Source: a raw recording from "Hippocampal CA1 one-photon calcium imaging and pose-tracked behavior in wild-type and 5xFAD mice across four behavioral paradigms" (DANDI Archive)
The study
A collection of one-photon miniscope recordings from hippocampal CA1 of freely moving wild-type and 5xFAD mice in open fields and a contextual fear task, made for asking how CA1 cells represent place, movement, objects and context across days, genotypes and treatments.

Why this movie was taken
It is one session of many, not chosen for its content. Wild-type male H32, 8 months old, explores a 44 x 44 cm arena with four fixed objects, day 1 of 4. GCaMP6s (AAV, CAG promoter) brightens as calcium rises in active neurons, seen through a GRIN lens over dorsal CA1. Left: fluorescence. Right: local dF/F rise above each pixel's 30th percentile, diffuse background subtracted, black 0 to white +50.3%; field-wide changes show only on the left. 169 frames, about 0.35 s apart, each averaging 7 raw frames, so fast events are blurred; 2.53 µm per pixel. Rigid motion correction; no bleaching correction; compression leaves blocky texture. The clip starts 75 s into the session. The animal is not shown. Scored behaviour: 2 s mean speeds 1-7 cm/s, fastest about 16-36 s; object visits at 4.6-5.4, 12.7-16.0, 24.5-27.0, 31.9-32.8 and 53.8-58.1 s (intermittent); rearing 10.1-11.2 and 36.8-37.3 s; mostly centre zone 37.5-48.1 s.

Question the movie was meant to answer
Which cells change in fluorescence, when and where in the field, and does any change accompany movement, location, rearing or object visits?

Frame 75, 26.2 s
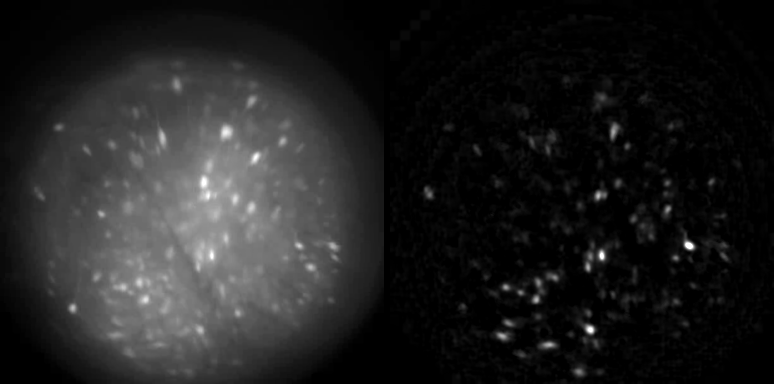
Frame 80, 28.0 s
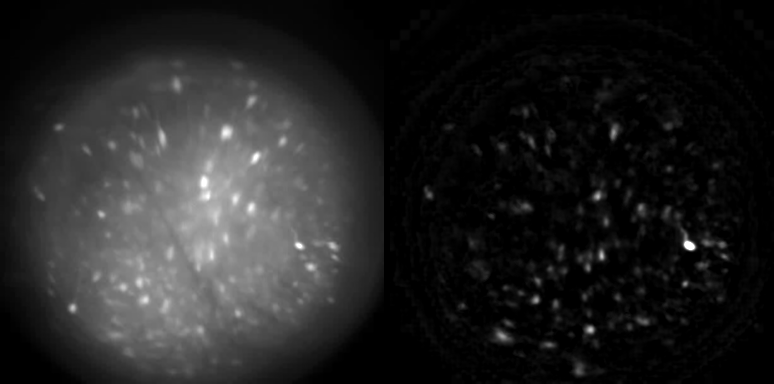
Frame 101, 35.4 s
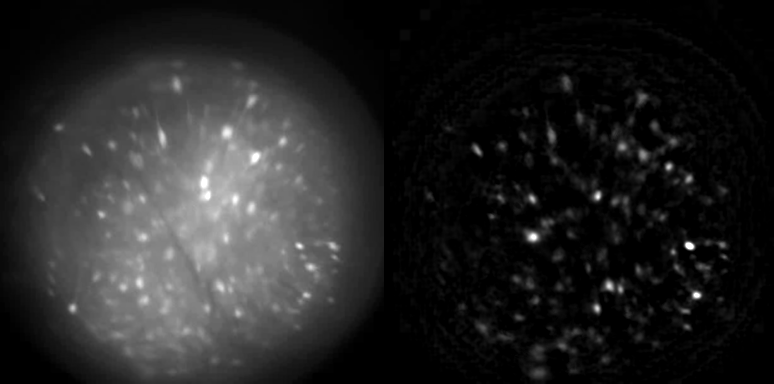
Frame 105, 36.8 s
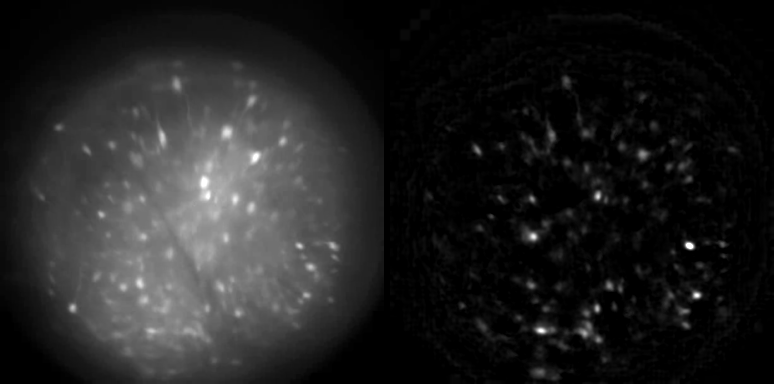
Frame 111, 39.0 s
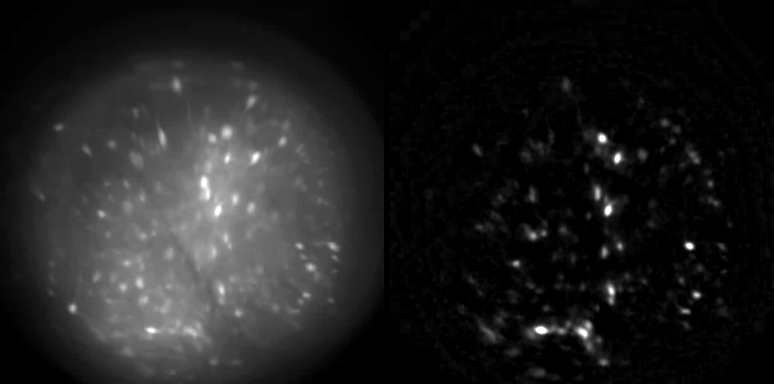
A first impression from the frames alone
One very large, prolonged event with its process lit: a possible plateau-type event that could create a place field. Frames: after weak earlier events this soma climbs from 25.9 s to about 29.4 s, saturates the dF/F display, lights a curved process, and is still detectable near 48-51 s. It is the longest and among the strongest responses in the clip. Known: in CA1, long dendritic plateau potentials with large bursts can form new place fields within one traversal (behavioural time scale plasticity), and such events are expected on a first day in an arena with objects. Inference: this fits a plateau-like event while the mouse leaves an object at its fastest scored speed. The display limit, an interneuron, sensor overexpression or an unusually slow calcium clearance could also explain it.

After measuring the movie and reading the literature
One huge calcium burst, slow to fade
One hippocampal cell in an exploring mouse gave the brightest response of the minute; most of its drive came within about four seconds and the rest is mainly a slow fade, so a memory-forming 'plateau' is possible but could not be tested here.

What cannot be tested comes first: whether this event was a dendritic plateau, and whether it wrote a place field. The clip has one large event of one cell, no position trace and 30 s of aftermath.

The event itself is real. A CA1 cell at the right of the field is silent for 20 s, gives a small response at 21.3 s, and from 25.9 s climbs to the brightest response among 317 sites. A thin curved process, about 60 µm traced, lights with it. Its outer quarter may belong to a neighbour. Two details need correcting. The event is tenth of 317 in width, not the longest, and its flat top on the right panel is display clipping over 48 frames.

How long was the cell driven? Soma-edge pixels that never clip show a volley of about 2 s and a second at 29.1-29.4 s, followed by decay with a time constant near 9.5 s. The process fades with a time constant of 2.2-4.6 s in six of six fits of its inner part, so strong firing probably did not last through the soma's long tail. One set of results goes against a purely passive tail. In three of three cells with both a small and a giant event, the small one faded faster. Either decay slows when the signal is very large, or weak firing continues. Using this cell's own small-event decay, about 14% of the drive would come after 30.5 s.

The lit process does not mark a special dendritic event. It also lights in the small event, at a similar proportion to the soma with two-sided background, although one-sided backgrounds change the proportion. A burst spreading into a branch would look the same.

Movement and objects are not needed for such a waveform. In the same mouse on day 4, sitting in a corner, two other cells give giant events with time constants of 8.6 and 11.1 s. Broad, slowly rising events appear in four of five other movies. This cell is not visible in the one day-4 clip, weak evidence since the mouse stayed in a corner.

The nearest paper I opened reports that larger isolated somatic events in CA1 often make no place field, and that somatic calcium cannot identify a plateau (PMC12483510); another makes a similar reservation (PMC13247236). The dataset record says nothing about this cell. What is left as new is a single untested example.

Commitment: a strong two-part burst with a mostly passive slow decline, about 65%; some continued firing about 25%; a plateau underneath, compatible with either, about 25%; a plateau that wrote a place field about 8%. Frame averaging hides spike timing but could not have created the event. Whole-session traces with position would settle the last point.

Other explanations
1. Plateau-driven complex burst, no claim about place: about 25%, overlaps with the best account.
For: large, about 2 s of sustained drive, day 1.
Against: the process also lights in the small event; somatic calcium at 0.35 s cannot identify a plateau.
2. Plateau that writes a place field: about 8%.
For: new arena, 6-7 cm/s.
Against: smaller event 4.6 s before; no second large event in the next 30 s; not active in 1 of 1 day-4 clips (weak, mouse stayed in a corner). Published larger events often make no field. Not testable here.
3. Burst plus weak continued firing for 10-20 s: about 25%.
For: giant-event decay is slower than small-event decay in 3 of 3 cells.
Against: faster fading of the process.
4. Interneuron: about 10%. For: the CAG promoter is not cell-type specific; in-plane process. Against: silent for 20 s, two events in a minute.
5. Overexpression or unhealthy cell: about 15%, overlaps with slow decay. For: viral sensor, slow decay. Against: low baseline and near-complete recovery.
6. Artefact of display or motion: under 2% for the event; the flat top on the right panel is clipping.
7. Process of another cell: about 5% for the inner part (follows the soma, r 0.72-0.89); open for the outer end.

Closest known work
Nearest opened: PMC12483510 (passages). Same: large somatic calcium events in mouse CA1 and whether they form place fields. Differs: two-photon, head-fixed, repeated laps with position. It reports that larger solitary events often form no field and that somatic imaging cannot establish a dendritic plateau. What is left as new here is only a single example with a visible process in a freely moving mouse, without the test.
PMC13247236 (passages opened). Same: rare large 'plateau-like' CA1 events, more on the first day. Differs: odour task, later responses measured; concedes some may be large somatic bursts.
PMC8775446 (passages opened). Same: CA1 miniscope, AAV-DJ-CAG-GCaMP6s, free exploration. Differs: circular track, place tuning, no processes.
PMC6974354 (not opened; abstract): coupled soma, trunk and tuft GCaMP6s signals in cortical layer 5.
PMC11265795 (not opened; abstract): aberrant calcium waves after viral sensor expression, spatially confined waves rather than one cell.

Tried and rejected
Whole-soma amplitude for kinetics: rejected, clipped. 'Longest event': rejected, 10th of 317. 'Process lights only in the big event': rejected. My first claim that slow decay is a fixed property of the cell: withdrawn, since small events fade faster in 3 of 3 cells. 'Equal process/soma ratio in both events': narrowed, holds with two-sided background only. Circular-spot traces on the process: mixed with neighbours, replaced by cross-ridge contrast. Mirror control line: no rise, but too noisy (SD about 4) to be strong. Day-4 search: fields register (correlation 0.85, shift -1,-2 px), nothing at the cell's place (range 11-18 levels), weak because of the corner. Speed or object link: one event, not tested. Decay times above about 12 s in a check: weak or mixed sites, not used.
Averaging 7 raw frames and lossy compression cannot create a 10 s event with a defined soma and process, but they hide spike timing and any sub-second double peak. Two-dimensional one-photon projection could merge a neighbour's fibre with the process. The 60 s excerpt could hide earlier or later events of this cell.

